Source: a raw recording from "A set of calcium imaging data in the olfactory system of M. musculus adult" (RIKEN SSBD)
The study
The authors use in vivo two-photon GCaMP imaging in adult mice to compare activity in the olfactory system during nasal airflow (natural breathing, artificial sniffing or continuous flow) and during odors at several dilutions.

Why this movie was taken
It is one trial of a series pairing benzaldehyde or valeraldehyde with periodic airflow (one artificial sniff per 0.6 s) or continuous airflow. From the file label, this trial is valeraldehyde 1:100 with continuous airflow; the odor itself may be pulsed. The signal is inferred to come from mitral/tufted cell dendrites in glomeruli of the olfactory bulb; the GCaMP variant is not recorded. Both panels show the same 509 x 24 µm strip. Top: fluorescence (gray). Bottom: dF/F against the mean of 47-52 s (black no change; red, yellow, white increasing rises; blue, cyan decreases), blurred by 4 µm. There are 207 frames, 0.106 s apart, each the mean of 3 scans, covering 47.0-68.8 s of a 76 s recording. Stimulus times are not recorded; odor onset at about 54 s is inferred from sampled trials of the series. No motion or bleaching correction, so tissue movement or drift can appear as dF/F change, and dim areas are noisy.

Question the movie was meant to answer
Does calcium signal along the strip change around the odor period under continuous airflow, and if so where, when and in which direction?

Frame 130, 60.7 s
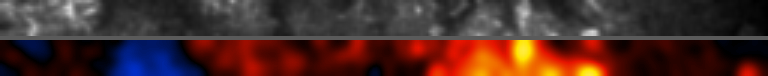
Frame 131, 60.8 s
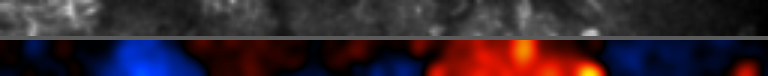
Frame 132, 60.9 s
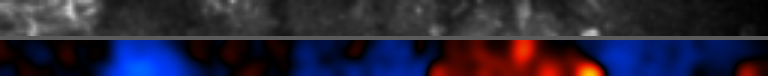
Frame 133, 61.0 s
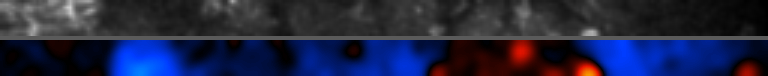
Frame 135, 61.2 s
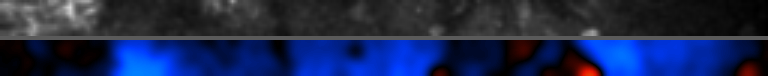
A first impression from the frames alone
The undershoot may reveal a hidden tonic drive present under continuous airflow before the odor. After the pulses stop, calcium falls well below the pre-odor mean. The notes put the deficit at roughly 20-35% in these glomeruli, while the brightest patch stays near rest. Fluorescence can only fall that far if a large share of the resting signal was calcium-dependent, so these mitral/tufted dendrites were probably tonically active before odor. The notes say steady airflow drive is hidden in the baseline. The undershoot gives a glomerulus-by-glomerulus estimate of at least how much activity that baseline contained. One idea is that continuous airflow holds some glomeruli tonically excited, and the odor train briefly removes that excitation by receptor desensitisation, presynaptic GABA-B inhibition or loss of mechanosensory drive. Spontaneous firing unrelated to airflow would look the same.

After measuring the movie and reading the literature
Post-odor calcium dip suggests active resting glomeruli
When a pulsed smell stops, calcium in several mouse olfactory glomeruli falls well below its pre-smell level, which suggests that part of their resting signal came from ongoing activity, but the size of the fall depends on which smell was used and nothing here shows that airflow supplies the activity.

First, what could not be tested: there is no reference fluorophore, no silencing and no airflow-off period, and the four continuous-airflow movies show one field. The undershoot is seen; firing as its basis is inferred; airflow and mechanism are untested.

After the valeraldehyde pulses end, several glomeruli drop far below their pre-odor level in 2 of 2 trials. Minima are -49% at 80-110 um, -35 to -40% in the middle glomeruli and about -60% at 400-475 um. The false-color panel, which keeps the detector offset, gives 18-35%, so true depth is uncertain. A slow pre-odor decline of up to 1%/s exists, but rebasing to the last pre-odor second changes these values by only a few points, and equal-length baseline windows never fall below -6.7%. Registration moves by under 0.3 um and neighboring patches take opposite signs. The display averages three scans, blurs, applies gamma and cuts the recording at 68.8 s. This can change depth, spread dips into the gaps (10-18%) and hide full recovery; it cannot create an odor-specific sign change.

Were these glomeruli active beforehand? Probably. At 400-475 um, benzaldehyde lowers the same baseline during the odor in 2 of 2 trials, by about 36% after rebasing, with only a brief bump and no undershoot afterward. That argues against indicator quenching after heavy calcium load. For the other glomeruli the inference rests on the undershoot alone.

The stronger claims fail or remain open. The undershoot is not a glomerulus-by-glomerulus readout of tonic drive: the middle glomeruli fall 30-35% after valeraldehyde but 0-5% after benzaldehyde (rebased), and the brightest glomerulus dips 24% and then overshoots rather than staying at rest. It gives an odor-specific lower bound at most. Airflow as the source is plausible because airflow pulses pace glomeruli in two periodic movies, but these image another field, and rat bulb neurons keep firing when the olfactory nerve is blocked.

The nearest known work links sub-baseline glomerular calcium to loss of ongoing glutamatergic drive; off-suppression and polarity switching are also reported. What is left as new is the odor-specific, seconds-long undershoot under continuous airflow. The probable source paper could not be read and may plot it. The decisive test is to switch airflow off and on without odor in this field, with a calcium-independent reference.

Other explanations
1) Focus shift, motion, bleaching or detector drift: about 3%. For: slow pre-odor decline in D, E, H and I. Against: it is 0.5-1.0%/s, whereas the undershoot is 30-59% within about 1 s; stable registration; flat left patch; H has the same drift in benzaldehyde trials yet ends at about -5%.
2) GCaMP quenching by activity-dependent acidification or indicator depletion: about 8%; a little more for B, D and E. Against: the most excited glomerulus (mean +264%) dips least of the six and recovers fastest; B (+48%) dips 49%; H/I fall during benzaldehyde without sustained excitation. For: D/E respond about half as strongly to benzaldehyde and hardly undershoot, as load dependence predicts. Column-wise response against undershoot: rho -0.14 and -0.15 (valeraldehyde), +0.61 and +0.49 (benzaldehyde); columns not independent.
3) Hemodynamic absorption: about 5%. Against: sharp borders, opposite signs, fast onset. No vessel measurement.
4) Tonic firing intrinsic to the bulb or spontaneous receptor-neuron firing, unrelated to airflow: at least as likely as airflow drive. Rat bulb spontaneous firing survived olfactory-nerve lidocaine (PMC3166066).
5) Route of removal: receptor desensitization, presynaptic inhibition, receptor-level inhibition, or bulbar inhibition. Undecided; no input signal was imaged.

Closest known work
Nearest: PMC8059884 (opened, passages): glutamate and calcium imaging of mitral/tufted glomeruli; suppressive calcium responses nearly always accompany suppressed glutamate, read as reduced excitatory drive. Same: sub-baseline signals reveal ongoing drive. Left as new: the odor-specific, seconds-long undershoot after excitation under continuous airflow, in one field.
PMC8474650 (opened): two-photon mitral/tufted glomeruli include ones suppressed by odor (9/500), polarity switches (18/500) and off-activity followed by suppression (2/500). Same: suppression and complex off-dynamics. Differs: no tonic-drive estimate in what was read; different protocol.
PMC6597857 (opened, passages): detection of suppression by GCaMP6f depends on baseline activity. Same logic; differs: inhalation-triggered averages of cells.
PMC3166066 (opened, passages): spontaneous firing persists after olfactory-nerve block in rat; weighs against a sensory or airflow source.
PMC7378796 (opened, passages): sniff-locked baseline activity; no continuous-flow undershoot in what was read.
PMC7335155 (opened, passages): OSN antagonism, a possible receptor-level route; no post-odor undershoot in what was read.
PMC3610170 (opened, passages): nothing on undershoot in what was read.

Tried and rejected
Matching continuous and periodic fields by lag and mirror search: best correlation about 0.5 against 0.93-0.97 within the continuous set; rejected as the same field. 0.6-s pacing in the continuous baseline: 0.2-2.4%, no clear peak, while the same measure finds 3-18% in periodic movies. Predicting undershoot from response size across columns: weak, or of opposite sign. Baseline autocorrelation and fluctuation as independent evidence of tonic firing: lag-1 correlations of about 0.2-0.7 in all patches including the left one, not diagnostic. Rapid inhibition at benzaldehyde onset in H/I: first read from the plot, then dropped because it is close to single-frame noise and starts before the detected onset in movie 25.

